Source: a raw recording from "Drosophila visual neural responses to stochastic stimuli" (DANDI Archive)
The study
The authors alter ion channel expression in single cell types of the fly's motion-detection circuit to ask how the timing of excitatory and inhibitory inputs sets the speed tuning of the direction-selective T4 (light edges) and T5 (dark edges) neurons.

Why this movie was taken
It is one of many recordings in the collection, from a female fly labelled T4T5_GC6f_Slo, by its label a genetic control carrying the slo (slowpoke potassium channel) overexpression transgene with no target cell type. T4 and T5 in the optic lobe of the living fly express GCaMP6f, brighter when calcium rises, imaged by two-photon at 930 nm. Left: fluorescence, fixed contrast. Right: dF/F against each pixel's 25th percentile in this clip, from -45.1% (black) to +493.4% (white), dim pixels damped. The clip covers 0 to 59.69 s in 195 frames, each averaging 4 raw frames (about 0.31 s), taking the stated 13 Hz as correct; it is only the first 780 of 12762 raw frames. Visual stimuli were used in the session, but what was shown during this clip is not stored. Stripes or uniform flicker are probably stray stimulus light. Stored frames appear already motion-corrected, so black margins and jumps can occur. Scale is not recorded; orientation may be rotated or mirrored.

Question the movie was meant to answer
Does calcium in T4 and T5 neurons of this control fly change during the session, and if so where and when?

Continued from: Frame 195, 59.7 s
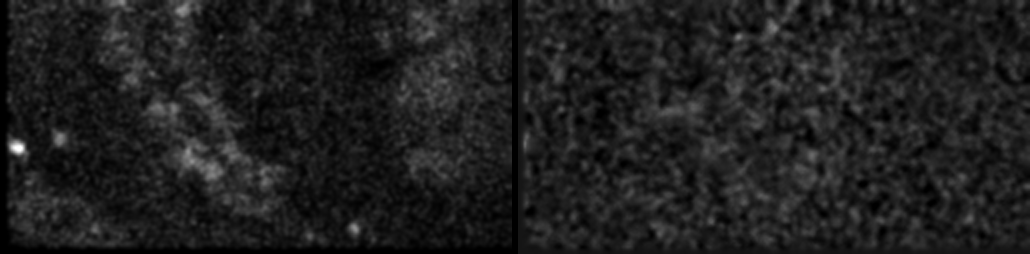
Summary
T4 and T5 dendrites compare excitation and inhibition from neighbouring points in visual space, and their axons carry direction signals to retinotopic lobula plate layers (PMC5582866). GCaMP6f reported low calcium for most of the clip, with long rests (12.9 to 20.6 s, 36.6 to 44.3 s, 50.8 to 54.5 s), interrupted by local episodes. A short burst at 0.3 to 1.8 s lit a cluster at the lower end of the band, then the top of the other strand. From 7.4 s a bent process and gap neurites led, and between 10.2 and 12.3 s terminal-like spots in the slanting band lit up in turn, mostly upward. Another upward climb came at 23.1 to 24.6 s. From 31.1 to 35.4 s, lobed arbors in the gap led, then activity ran from the top of the band downward and passed between its parallel strands. At 45.5 to 47.1 s it ran down the strand facing the gap. From 55.4 s the gap arbors and bent process led again, followed by the top of the band, its lower end and a short upward climb, nearly at rest by 59.7 s. Such staggered, brief rises suit small groups of neurons driven by local motion.

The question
Partly answered. Calcium almost certainly changes in labelled T4/T5 neurites: dF/F is near baseline at 0, 20.6, 43.1 and 54.5 s but strong in the band at 0.6 to 0.9, 10.8 to 12.3, 23.1 to 24.0, 32.3 to 35.4, 46.2 to 46.8 and 57.2 to 59.1 s. Rises are local and sequential, and neuropil that does not respond keeps its position and texture. In the gap, low baseline inflates dF/F, but neurites recurring in the same shape at 31.4 and 55.7 s make calcium likelier than a depth shift. No stimulus is recorded, yet a faint uniform glow, probably stray screen light, rises at about 7 to 13, 31 to 37 and from 55 s and falls at about 20 to 27 and 44 to 51 s. Three other control flies show the same glow at the same times. The later episodes fall in these transitions and the rests in the steady phases, which ties activity to the stimulus indirectly. The clip cannot prove which responses are T4 or T5, identify layers or show any slo effect, and it covers only the first minute of the session.

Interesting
1. Band activity recurs about every 12 s, with gap arbors joining strongly every 24 s, only while the screen apparently brightens. Alternating light and dark edges would explain this, with T4 and then T5 dominating. Sure of the timing, moderately sure of the cause. Test: align the full recording with stimulus logs.

2. Activity climbs the band near 11, 23 and 59 s, runs mainly downward near 34 and 46 s, and passes between strands at 35.4 s. Edge direction may switch, so that differently tuned lobula plate layers take turns, or local motion may visit successive points. Low confidence. Test: map layers anatomically and present edges in four directions, light and dark separately.

3. Gap arbors, nearly invisible at rest, stay active for about two seconds, longer than most band terminals, and their two lobes rise and fall with the bent process throughout the clip, including a second joint rise at 34.2 s. They could be one T4/T5 cell, or another cell type expressing the driver, with prolonged input. Fairly sure they are driven together, unsure of identity. Test: volumetric imaging with a calcium-insensitive red marker, plus sparse labelling to trace the process.

